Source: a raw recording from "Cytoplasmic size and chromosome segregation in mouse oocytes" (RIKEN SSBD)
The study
The authors artificially halve or double the cytoplasm of mouse oocytes, film controls alongside, and ask whether cytoplasmic size affects the acentrosomal spindle and chromosome segregation in meiosis.

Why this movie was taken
It is one of many live recordings made to compare oocytes of different cytoplasmic size. Whether this oocyte is halved, doubled or a control was not recorded, and it was not chosen for what it shows. Left panel: confocal fluorescence, maximum projection of 11 planes 4 µm apart; green (EGFP) is probably spindle microtubules and magenta (mCherry) probably chromosomes, both inferred. Right panel: transmitted light, middle plane only. 199 frames, about 5.03 min apart, 0 to 995.1 min; 0.119 µm per pixel, 53 µm field, so the whole cell may not fit. The stage at the first frame is not recorded. Sixteen frames are missing and black. Jumps of the whole field are probably the microscope re-centring. Images are smoothed, gamma 0.8, with fixed contrast per channel; bleaching is uncorrected. The projection hides depth.

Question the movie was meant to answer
How do the spindle and chromosomes of this oocyte behave during meiosis I, for comparison between oocytes with different amounts of cytoplasm?

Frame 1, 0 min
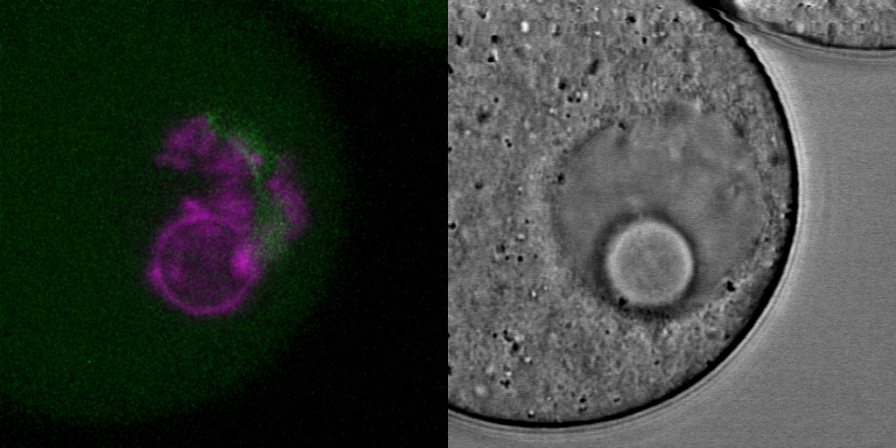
This is a fully grown mouse oocyte arrested in, or just leaving, prophase I, with a large nucleus (the germinal vesicle) holding paired homologous chromosomes. When meiosis resumes, CDK1 activity breaks down the nuclear envelope and condenses the chromosomes. Mouse oocytes lack centrioles, so many acentriolar microtubule-organizing centres (MTOCs) and chromatin-driven nucleation build a microtubule ball, which motors then sort into a bipolar spindle. Homologues normally separate after the spindle checkpoint is satisfied, and the spindle moves to the cortex so that one set leaves in a small polar body. The experiment asks whether cytoplasmic volume, which sets the supply of spindle components and dilutes nuclear factors and checkpoint signals, alters this.

Here the oocyte is probably at the edge of nuclear breakdown. The germinal vesicle, about 25 µm wide and lying off-centre near the cortex, is still a smooth, organelle-free area, and its nucleolus is intact. Chromatin (presumed mCherry) rings the nucleolus, as in transcriptionally silent, maturation-competent oocytes, and also forms clumps not yet resolved into separate bivalents. Presumed microtubules concentrate along the cortex-facing chromatin, probably from perinuclear MTOCs; projection cannot show whether they have entered the nucleus. No spindle exists yet.

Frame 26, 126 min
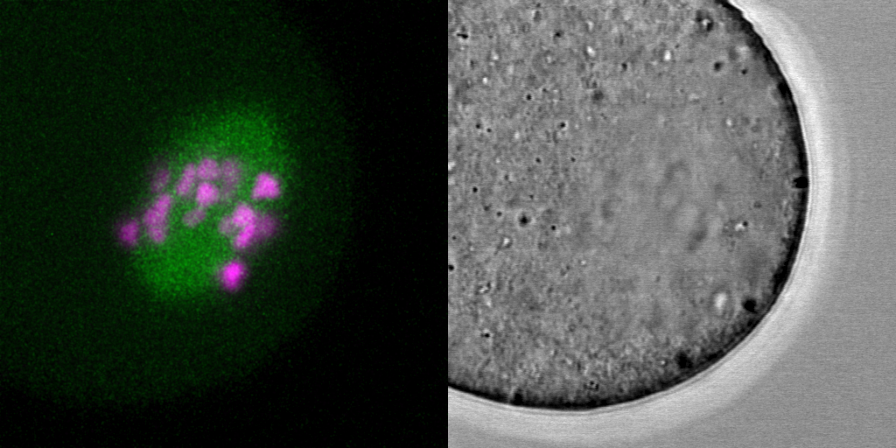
The oocyte has resumed meiosis and reached prometaphase I, and its microtubule mass is becoming bipolar. The nuclear envelope and nucleolus are still visible at 5 min but gone by 10 min, supporting the earlier reading of imminent breakdown. Chromatin has then condensed into bright clumps, one still ring-like, probably around the nucleolar remnant, with only a faint microtubule patch alongside from about 15 min. CDK1 activity probably drives both changes. The cell also bulges around the chromatin from 10 min and rounds up again between 30 and 45 min; the cause is unclear.

Microtubules then envelop the chromosomes, probably through Ran-GTP-driven nucleation and MTOC recruitment. From 40 to 85 min the mass lengthens from about 18 to 23 µm while the clumps resolve into separate bodies, presumably bivalents, spread along it and often at its edge. Motors such as kinesin-5 probably drive this extension. By 126 min most chromosomes have drawn back to mid-spindle, leaving microtubule-rich ends. This resembles the prometaphase belt known in mouse oocytes, but outliers remain and there is no metaphase plate.

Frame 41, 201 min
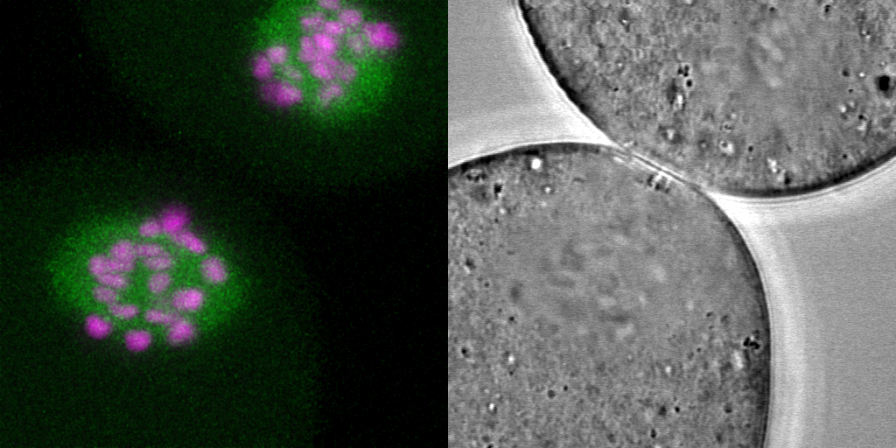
The oocyte remains in prometaphase I: it now has a recognisable bipolar spindle, but has not gathered its chromosomes into a plate. From 141 to 161 min, microtubules extend beyond the chromosomes at both ends, and several presumed bivalents lie stretched along the spindle axis. That stretch suggests opposing pulls on homologous centromeres, although kinetochores are unlabelled and attachments may be lateral or unstable. In other mouse oocytes, stable end-on attachments build up over hours, which would fit the persistently broad chromosome zone.

After 161 min the spindle does not lengthen, and the bivalents spread at least as widely, many at its edges, so the belt noted at 126 min has not tightened.

Between 176 and 201 min the spindle axis turns by well over 45°. The spindle also shifts around the cell at a similar distance from the cortex, so the whole oocyte is probably rolling; active spindle rotation may contribute. A neighbouring oocyte, pressed against this one, also has scattered chromosomes within microtubules.

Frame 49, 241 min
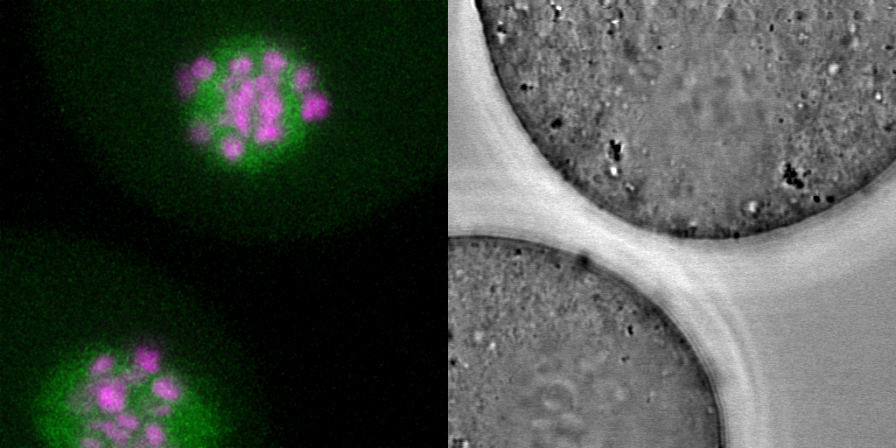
The oocyte remains in prometaphase I, with its bipolar spindle maintained but no metaphase plate. The microtubules keep their length and chromosome-poor ends. The bivalents vary in spread between frames without forming a sustained tighter belt, and at 241 min the lower part of the spindle is out of view. They are probably still being repositioned by chromosome motors and microtubule attachments that have yet to stabilise.

The neighbour, previously called scattered, shows how orientation affects this reading. At 206 min its bivalents form a band across the spindle, with microtubules on both sides. From 216 min they encircle and fill a round microtubule mass, as expected if the spindle has turned end-on to the view, so this spread need not mean lost alignment.

The two oocytes are still pressed together at 226 min but have separated by 236 min, and their formerly flattened cortices are rounded, consistent with cortical tension. The separation itself may be passive drift. Neither oocyte shows anaphase or a polar body.

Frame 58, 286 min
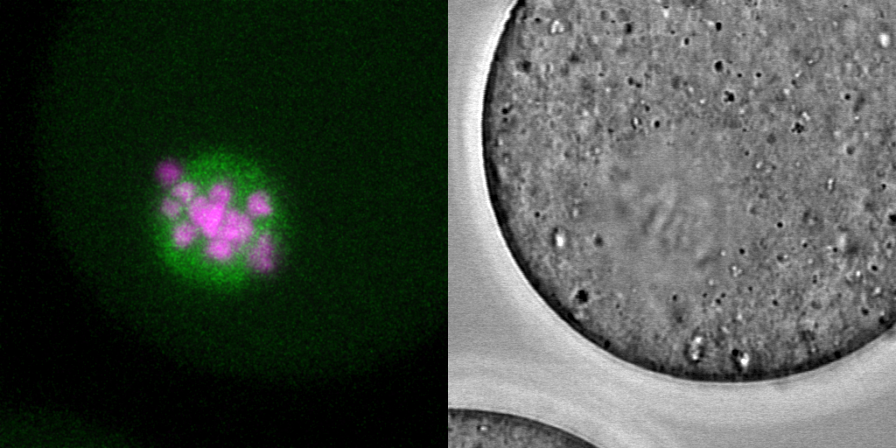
Both oocytes remain in meiosis I with no sign of anaphase or a polar body. The oocyte followed so far leaves the field, so the neighbour becomes the subject. In its last full view, at 256 min, the first oocyte has separate bivalents scattered across a rounded microtubule mass, with some at the edge. If its spindle is tilted, this overstates the disorder.

The neighbour's bivalents fill and encircle its microtubules until 271 min. By 281 min they form an oblique band, with microtubules on both sides, which persists at 286 min. The band is nearly as long as the earlier ring was wide, so the spindle has probably turned from end-on towards side view; some congression may contribute. This supports the earlier end-on reading. Transmitted light now shows parallel ridges across the band, probably bivalents lying along the spindle axis, as expected when homologues are pulled towards opposite poles. Bivalents at the band's ends and its uneven width suggest late prometaphase rather than a tight metaphase plate. Its spindle has not clearly moved closer to the cortex.

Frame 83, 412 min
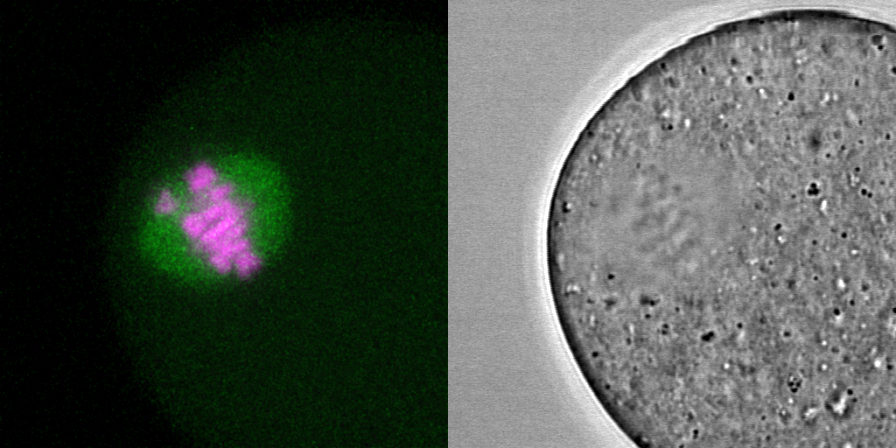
The oocyte gathers its bivalents into a near-metaphase plate but has not entered anaphase. At 307 min they are still scattered across the microtubules; by 327 min they have drawn into a narrower band, and by 352 min a compact plate crosses mid-spindle with microtubules on both sides. As the microtubule mass also lengthens from round to barrel-like, the spindle has probably turned further into side view, exaggerating the tightening. The band persists through 392 min, however, so congression probably contributes, as end-on kinetochore attachments stabilise and chromosome motors centre the bivalents.

Alignment remains imperfect: one body protrudes at the plate's edge, and from 377 min a small, dim body stands off the plate toward the cortex-facing pole in most frames, still there at 412 min. Such persistence over about 35 min makes a misaligned bivalent likely; a separated homologue cannot be excluded. Homologues otherwise show no separation, and the plate broadens slightly after 380 min.

The spindle now points one pole obliquely toward the nearby cortex, and its chromosomes lie about 12–13 µm from the projected cell edge, against 16–17 µm at 307 min. This would fit early actin-driven migration, but cell rolling makes it uncertain.

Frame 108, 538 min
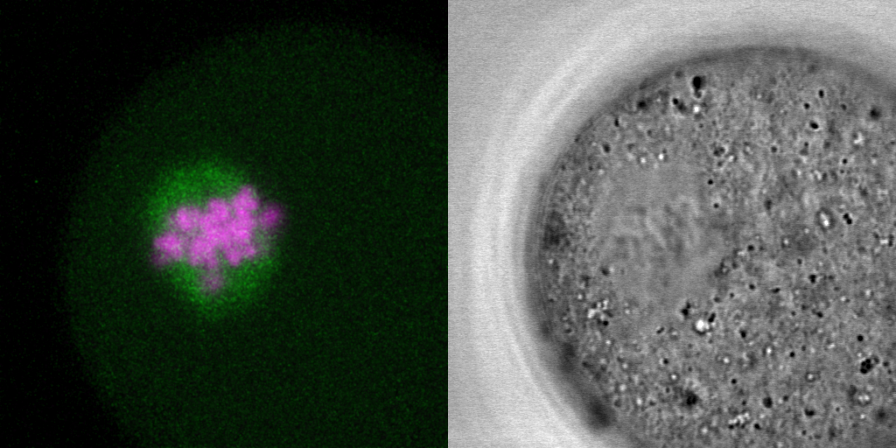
The oocyte forms its narrowest plate so far but stays in meiosis I, with at least one body repeatedly off the plate and no anaphase or polar body. At 422 min a dim body still stands toward the cortex-facing pole. By 432 min most bivalents form a plate about 6 µm thick with microtubules on both sides, and parallel ridges across it again fit homologues under tension along the spindle axis. The stray body then lies at one tip of the plate, and by 452 min a dim body is again off it toward that pole. A bivalent with unstable or unbalanced attachment would behave this way and could keep checkpoint signalling active; delayed APC/C activation for other reasons is also possible.

By 472 min the bivalents fill a round microtubule profile about as wide as the plate was long, as expected if the spindle has turned end-on. One body still stands clear of the group from 492 to 508 min. By 513 min a band reappears, so alignment was probably not lost; cytoplasmic landmarks also shift, favouring rolling of the whole cell. At 538 min the band is broader, and a dim body lies toward the opposite pole.

The spindle centre now lies about 17 µm from the projected cortex, farther than the 12 µm at 412 min, so these views do not support sustained migration.

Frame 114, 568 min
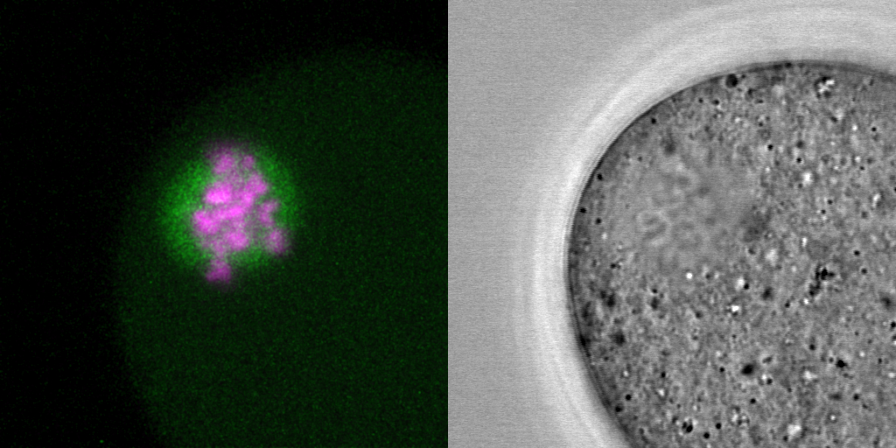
The oocyte stays in meiosis I with at least one bivalent apparently misaligned, and neither anaphase nor a polar body appears. At 543 min most bivalents form a fairly narrow, side-on band, yet one body hangs off it toward a pole. Tilt alone would not readily explain this, so it strengthens the misaligned-bivalent reading. Its attachment may be unstable or unbalanced; whether it delays APC/C activation is unknown.

The band then swings steeply and broadens, and by 568 min the bivalents spread across a rounded microtubule mass, with bodies at its edge. Meanwhile, in transmitted light, the parallel ridges give way to spots and then small rings, as expected if bivalents are viewed increasingly along their length. The spindle is therefore probably tilting toward end-on again, and cytoplasmic landmarks also shift, favouring whole-cell rolling, though some real loss of alignment is possible.

The spindle appears nearer the cortex from 553 min, but rolling could produce this without migration.

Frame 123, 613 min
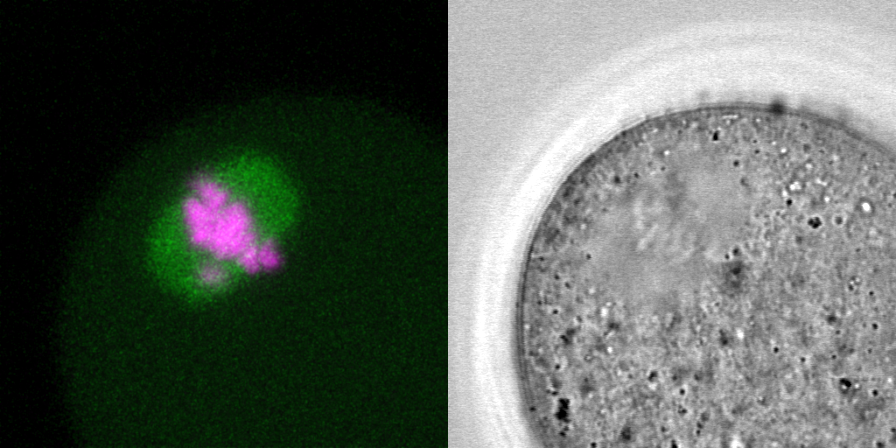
The oocyte remains in late prometaphase I, with most bivalents gathered at mid-spindle but some still outside the plate, and no anaphase or polar body. Between 573 and 583 min the broad cluster of bivalents becomes a band across the spindle, flanked by microtubules, and parallel ridges reappear in transmitted light. Such rapid apparent tightening fits the spindle turning back to side view, supporting the earlier end-on reading over lost alignment.

The bipolar microtubule barrel then persists, but alignment does not clearly improve. At 598 min one body sits off the band toward a pole; by 603 min it is hard to separate from the other bivalents, and at 613 min a dim body lies on that same side. This may be one bivalent with unstable attachment shifting to and from the plate, though rolling and overlap prevent certain tracking. Unattached kinetochores could still be delaying APC/C activation.

The spindle lies roughly parallel to the nearest cortex and no closer to it, giving no sign of sustained migration.

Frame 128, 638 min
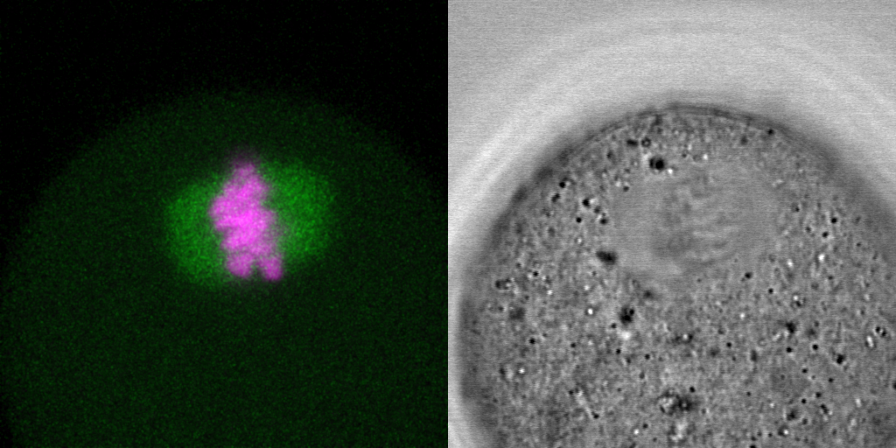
The oocyte improves its chromosome alignment but remains in meiosis I, with no homologue separation or polar body. The dim body that lay toward one pole at 613 min appears to rejoin the plate: at 618 and 623 min a lobe on that side sits against the band, and from 628 min no separate body is visible. Because the microtubule barrel stays side-on at a similar length, tilt is a less likely explanation than in earlier swings, although overlap in depth could still hide a stray bivalent. Chromosome motors and a corrected kinetochore attachment could have brought it in.

The plate is still several micrometres thick and uneven, so tight metaphase alignment is not established. Ridges along the spindle axis persist, fitting bivalents under tension. If all kinetochores are now stably attached, checkpoint signalling should fall, but this movie cannot report that.

The spindle axis turns while staying roughly parallel to the nearest cortex and no closer to it. Cytoplasmic landmarks shift too, again favouring whole-cell rolling over migration.

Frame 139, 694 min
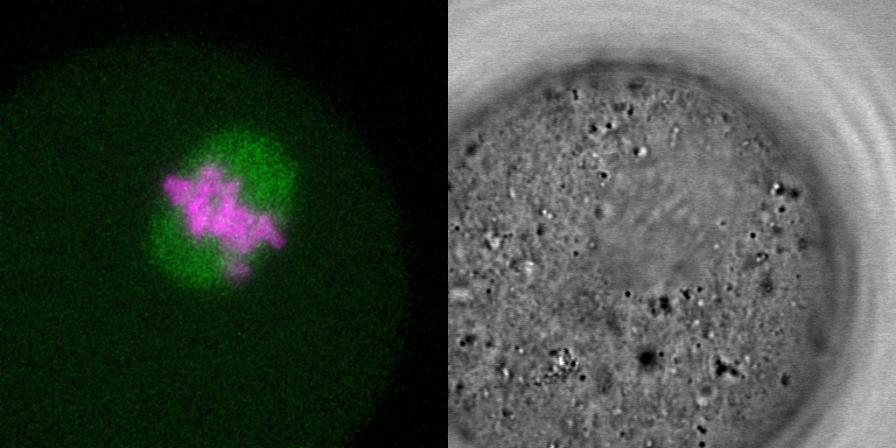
The oocyte remains in meiosis I without anaphase or a polar body, and the alignment improvement at 638 min does not last. At 648 and 663 min the bivalents still form a band across the spindle, but by 673 min the band is broader, with bodies protruding. By 684 min one body sits clear of it toward the pole facing the cell interior, and at 694 min a dimmer body lies there, close to the band. A bivalent has probably slipped from an unstable or unbalanced attachment, or came back into view as the spindle tilted. Either way, biorientation of every bivalent cannot be assumed. Ridges along the axis persist, so most homologues are probably under tension.

The spindle axis swings by roughly 40° in view while the spindle also shifts around the cell, taking it from nearly parallel to the nearest cortex to pointing one pole almost straight at it. Rolling in the image plane would not change that angle, so the spindle may be reorienting within the cell, although out-of-plane rolling could mimic this. Its centre is no closer to the cortex, so migration remains unsupported.

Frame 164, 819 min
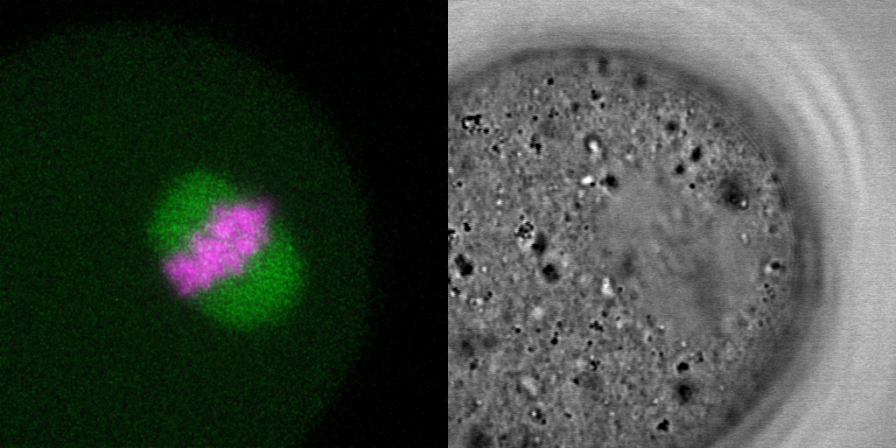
The oocyte regains its chromosome alignment but stays in meiosis I, with no homologue separation or polar body. At 714 min one body, probably a bivalent, stands clear toward the interior-facing pole, and at 734 min another protrudes on the opposite side. By 754 min both lie against the band, and by 779 min the plate is compact, probably as attachments are corrected and motors centre the bivalents. The spread at 789–799 min accompanies a large swing of the axis, so tilt may explain it, although one small body again lies toward the interior-facing pole. At 819 min the plate is compact again, about 6–7 µm thick, without visible stragglers.

The spindle keeps its length, about 18 µm, and its centre is no closer to the cortex.

The oocyte's projected outline is about 57 µm wide, against 72–75 µm for another, apparently intact oocyte of this dataset. That is roughly half the volume, so its cytoplasm was probably halved. If small cytoplasm makes the spindle checkpoint stricter, this could help explain the prolonged wait; suboptimal culture or light exposure could too.

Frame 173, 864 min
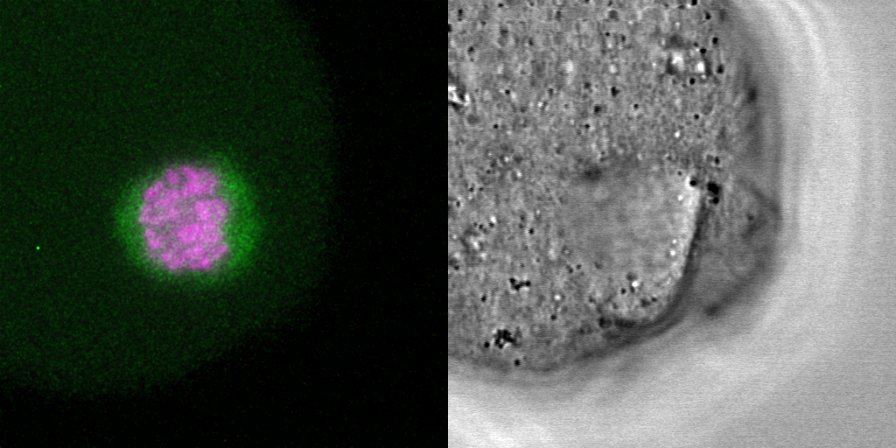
The oocyte abruptly deforms its cortex beside the spindle, which may mark the start of meiosis I division, though homologue separation is not established. Through 844 min it remains in meiosis I: microtubules flank a band of bivalents, with bodies protruding from its edge. The broadening at 834 and 849–854 min comes as the microtubule profile rounds, so tilt explains it better than repeated loss of alignment.

Between 854 and 864 min the chromosomes become a more compact, nearly round disc within a microtubule ring, as expected for a spindle seen end-on. Two sets separating in depth would overlap in this view, so early anaphase could be hidden.

At 864 min transmitted light shows a sharp crease against the organelle-poor spindle region and a clear bulge beyond it. Spindle-induced actomyosin contraction could be starting polar-body extrusion. A bleb or membrane damage could look similar, and no chromosomes are visible in the bulge, so a polar body cannot yet be called.

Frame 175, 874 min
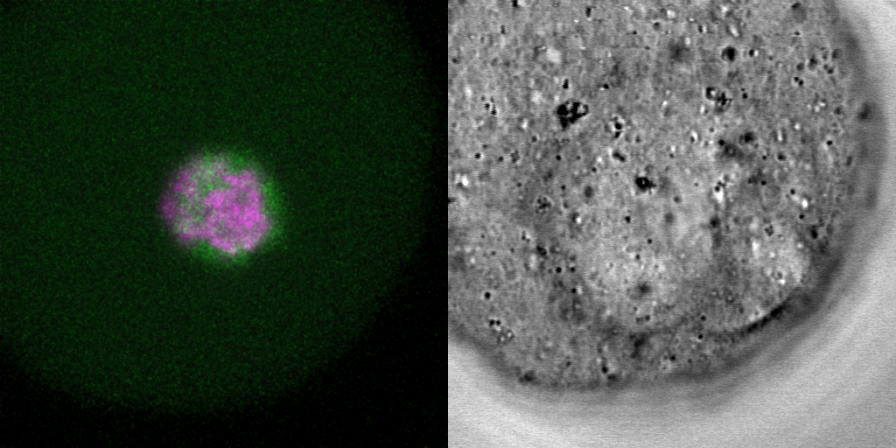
The oocyte has probably begun anaphase I, with homologues separating. At 869 min a shallow, dimmer cleft crosses the chromosome disc between two curved groups, and both reach close to the microtubule edge; a tilted, hollow plate could look the same. By 874 min a compact, bright group overlaps a dimmer, more open one through which microtubules show, as expected if two sets lie at different depths on a tilted spindle. The likely cause is APC/C activation, with securin and cyclin B destroyed and separase cutting arm cohesin. Correct segregation cannot be judged.

The cortex stays active: at 869 min it carries a folded, rounded protrusion about 10 µm wide, gone from the middle plane by 874 min, through retraction or rolling. In mouse oocytes Cdk1 inactivation triggers anaphase and cortical protrusion together (PMC6168559), so this could belong to early polar-body extrusion. It lies some 16 µm from the chromosomes in projection and contains none visibly, so a separate cortical bleb is also possible. The spindle's projected distance from the cell edge rises from about 11 µm at 854 min to about 20 µm at 869 min, probably because its side of the cell has rolled toward the top or bottom of the stack. Whether it has reached the cortex there cannot be seen.

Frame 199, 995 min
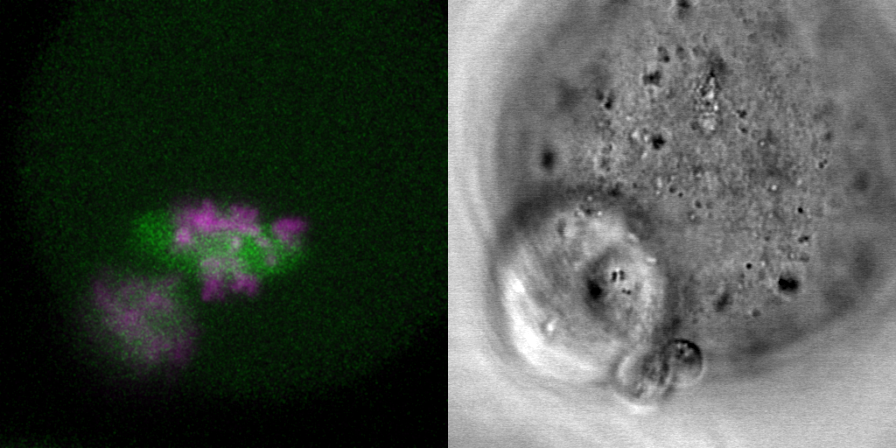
The oocyte completes meiosis I and builds a second spindle. By 880 min two compact chromosome sets lie side-on about 15 µm apart, with microtubules filling the space between them, confirming anaphase I. At 884 min they are about 16 µm apart and the cortex rises in two broad lobes, one over each set, so the spindle probably lay just beneath the cortex and parallel to it. By 895 min the sets overlap in view and the organelle-poor cortex forms a single dome about 24 µm wide. The spindle has probably rotated to push one end outward, as in meiosis II, where one of two protrusions is occupied after spindle rotation (PMC6168559); rolling of the cell could contribute.

The midzone meanwhile brightens and narrows from about 10 µm to 4 µm by 965 min, as expected if the contractile ring is bundling it towards a midbody. By 975 min it has faded and each chromosome set has its own microtubules.

At 995 min a polar body about 19 µm wide holds the dimmer set and fewer microtubules. In the oocyte, a new barrel carries chromosomes along both flanks of its waist: early meiosis II assembly, not a second anaphase. One body near its pole is unaligned, and segregation accuracy cannot be judged. Small round fragments beside the polar body suggest cortical blebbing. Despite the long delay, division was strongly asymmetric.

